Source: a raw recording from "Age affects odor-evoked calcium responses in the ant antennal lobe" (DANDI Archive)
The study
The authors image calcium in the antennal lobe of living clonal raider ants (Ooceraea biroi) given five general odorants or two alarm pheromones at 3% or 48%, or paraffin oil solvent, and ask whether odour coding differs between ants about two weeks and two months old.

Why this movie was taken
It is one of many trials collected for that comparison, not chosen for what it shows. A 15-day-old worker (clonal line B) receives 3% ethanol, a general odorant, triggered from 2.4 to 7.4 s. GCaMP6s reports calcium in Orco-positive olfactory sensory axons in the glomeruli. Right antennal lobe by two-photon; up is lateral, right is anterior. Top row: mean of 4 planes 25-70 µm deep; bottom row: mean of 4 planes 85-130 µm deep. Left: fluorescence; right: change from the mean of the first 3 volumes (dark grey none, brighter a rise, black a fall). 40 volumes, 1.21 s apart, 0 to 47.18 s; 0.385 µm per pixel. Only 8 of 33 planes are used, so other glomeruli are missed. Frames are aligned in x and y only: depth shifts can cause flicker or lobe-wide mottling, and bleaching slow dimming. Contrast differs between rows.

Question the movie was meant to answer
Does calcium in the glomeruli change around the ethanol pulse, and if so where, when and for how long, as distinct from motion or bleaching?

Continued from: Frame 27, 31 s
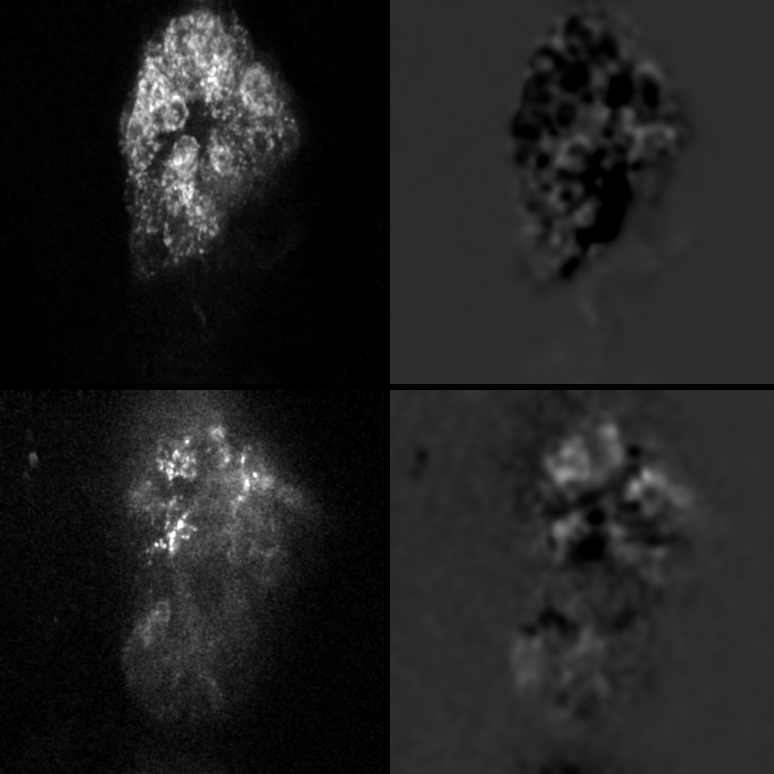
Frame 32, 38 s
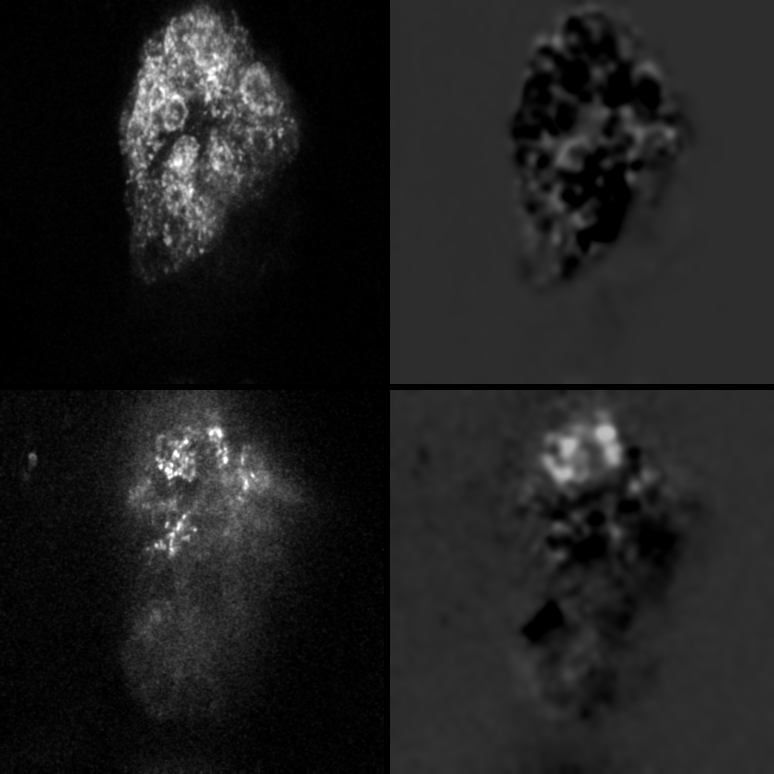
The lateral deep terminals build to a plateau at 36-38 s, 29-30 s after the ethanol trigger closed, which further separates them from the odour. Both patches strengthen from 31 to 34 s, lose about a third of their signal at 35 s, then reach about 45% above baseline as one broken ring of bright terminals, roughly 30 µm across, around a dimmer gap. That could be one large glomerulus or neighbouring ones, with more of it moved into the sampled planes, though spontaneous calcium entry could add to the signal.

The ringed medial-posterior glomerulus comes back almost to baseline at 33 s, while the lateral terminals are still rising, so the two again share a direction. It then fades through 34-35 s, recovers only faintly at 36 s and is almost lost by 38 s. Those returns are only about 4 s apart, so the earlier 5-6 s rhythm no longer holds here. The anterior strand stays bright until 36 s, then drops as neighbouring deep neuropil darkens. Shallow terminals remain mostly below baseline while the fibres beside them disappear, consistent with drift plus some bleaching.

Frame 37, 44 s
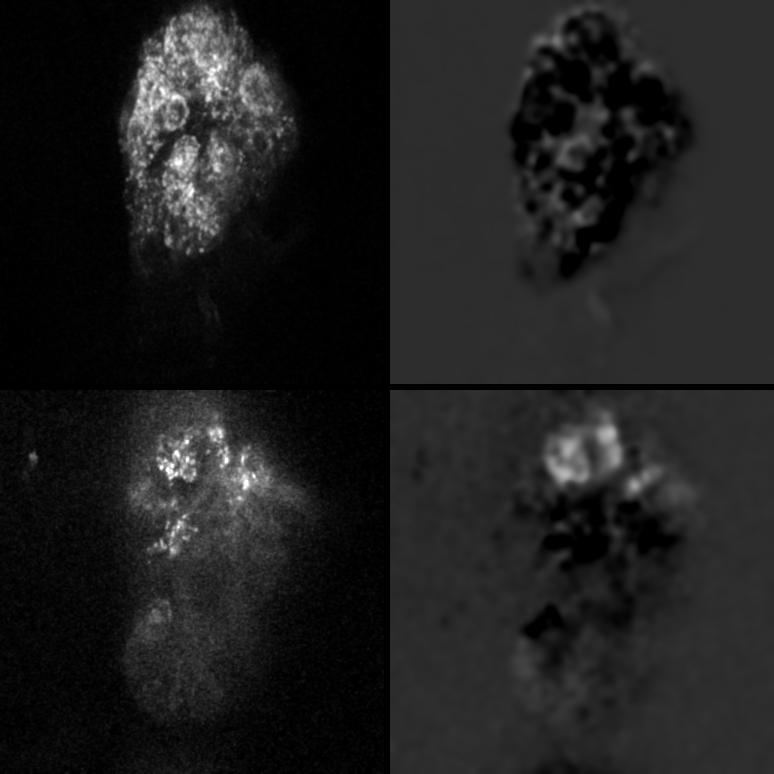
The lateral deep terminals stay well above baseline through 44 s, more than 36 s after the ethanol trigger closed. Such a long, late rise fits drift of their glomerulus into the sampled planes better than odour-driven calcium entry, though persistent spontaneous activity in these axons remains possible.

A smaller fluctuation rides on this, and the regions again change largely together. At 40 s the lateral terminals and anterior strand are bright, and the loss at the ringed medial-posterior glomerulus is smaller. The lateral terminals lose about half their signal at 41 s, the strand falls to about baseline and the ringed glomerulus to its lowest; all recover, at least partly, by 44 s with anterior haze. Around a drifted resting position, the same motion probably moves these regions in the same sense. The 40-to-44 s return, like the previous one, is shorter than the earlier 5-6 s cycle. Central deep terminals between these regions meanwhile sink to nearly 20% below baseline, as expected if they are leaving the planes.

Shallow terminals remain largely below baseline, while a curved fibre anterior-medial to the lobe is clearest at 42 s and nearly gone by 44 s as a medial one appears, again favouring movement.

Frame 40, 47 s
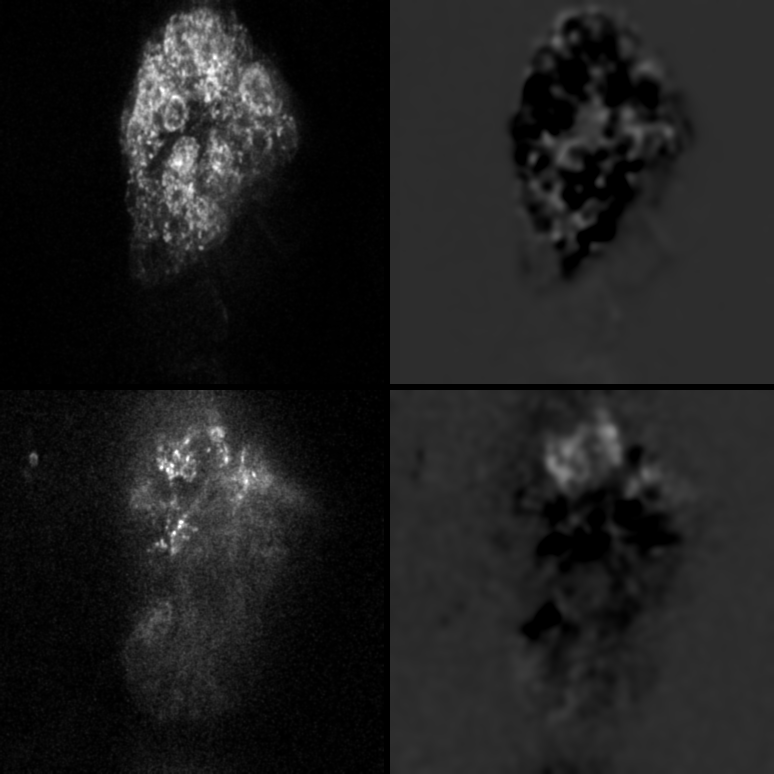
The lateral deep terminals reach their strongest signal of the recording at 45 s, 37 s after the ethanol trigger closed, and then collapse, and movement remains the simplest cause. Both patches of their broken ring are 50-55% above baseline at 45 s, slightly less at 46 s, then lose more than half by 47 s, about 6 s after the 41 s dip. That matches the spacing of their earlier falls at 18, 24 and 30 s. The ringed medial-posterior glomerulus keeps a faint outline but stays about 15% below baseline throughout, as do the central and anterior deep terminals, so it takes no clear part in this last swing.

The shallow terminals stay mostly below baseline, with patchy anterior recovery at 46 s that is largely kept at 47 s.

Overall, no glomerulus shows a rise clearly tied to the pulse. The 4-6 s lateral rise had the right timing, but similar or larger rises recurred without odour. A weak response hidden by motion, or one in unsampled glomeruli, remains possible.

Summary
Odorants open receptor-Orco channels on antennal sensory neurons. Their spikes drive calcium into axon terminals in the glomeruli, where GCaMP6s reports it as sensory input to the antennal lobe. Here Orco terminals filled the shallow lobe, with several glomeruli showing bright rims around dimmer cores, while deep terminals were sparser.

Two adjoining lateral deep patches rose at 4-6 s, during the 2.4-7.4 s ethanol trigger, the posterior one by about 30%, and were near baseline by 8 s. At 4 s most of the deep lobe brightened with them. The posterior patch rose weakly at 10-11 s; both rose clearly at 16-17, 19-21 and 28-29 s, stayed raised from 31 s as a broken ring and peaked at 45 s, 50-55% above baseline. A ringed medial-posterior glomerulus was often lost from view as they brightened and returned as they dimmed until about 30 s; from 31 s the two often changed together. Recurrence every 5-6 s, less regular after 30 s, with fibres coming and going, fits lobe movement through the sampled planes plus slow drift. Shallow terminals dimmed patchily by about 12% on average, with shifting mottling, so bleaching can explain only some of the loss.

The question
The movie answers partly: signals change around the pulse, but no calcium rise can be assigned to ethanol. The only candidate is the lateral deep rise at 4-6 s, which faded at 7-8 s. It began with a deep-lobe-wide rise at 2-4 s, and rises as large or larger followed without a trigger, at 16 s and from 28 s on; the region was still raised at 47 s. The ringed glomerulus was dim at 0 s, before odour, and again at 11 s, while 18 s shows its outline restored. Shallow glomeruli gave only mixed changes.

Another recording of this ant shows what a response looks like: with 3% 3-hexanone, much of the anterior and medial deep lobe rose from about 4 s, reached roughly 30-50% and outlasted the pulse by more than 15 s. Nothing like that followed ethanol. In that recording the same lateral patches also brightened about 40% (posterior) and 25% (anterior) at 38-39 s, long after odour, which favours drift here too. A second ethanol recording of this ant shows no sustained rise, but the lateral terminals do not appear in its planes. A strong, sustained response in the sampled planes is therefore unlikely, but a weak one hidden by motion, or one in unsampled glomeruli, remains possible.

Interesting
1. The lobe seems to move on an apparent 5-6 s cycle that may have begun before odour. Haemolymph pumping or muscle contraction might drive it. I am fairly confident of the movement but not of its source or true rate, because 1.21 s sampling could disguise a faster rhythm. Faster imaging with a calcium-insensitive marker, which can correct intensity changes caused by brain deformation (PMC12214772), alongside heart and muscle recordings, would test this.

2. The lateral deep terminals stay raised from 31 s to the end while fluctuating. Drift is more likely, but persistent spontaneous firing would mean their baseline input varies; sensory neurons of this species do fire spontaneously in pupae (PMC13733831). Tracking them through all 33 planes with a reference fluorophore, then silencing the antennal nerve, would separate these.

3. Orco terminals outline several glomeruli and leave a persistent dark zone in the central shallow lobe. The rims probably reflect layered sensory input; the zone could hold tracts, other neurites or Orco-negative glomeruli. I am confident of the pattern, less of its cause. Synapsin staining with projection-neuron and interneuron labels would show what fills the cores and zone.

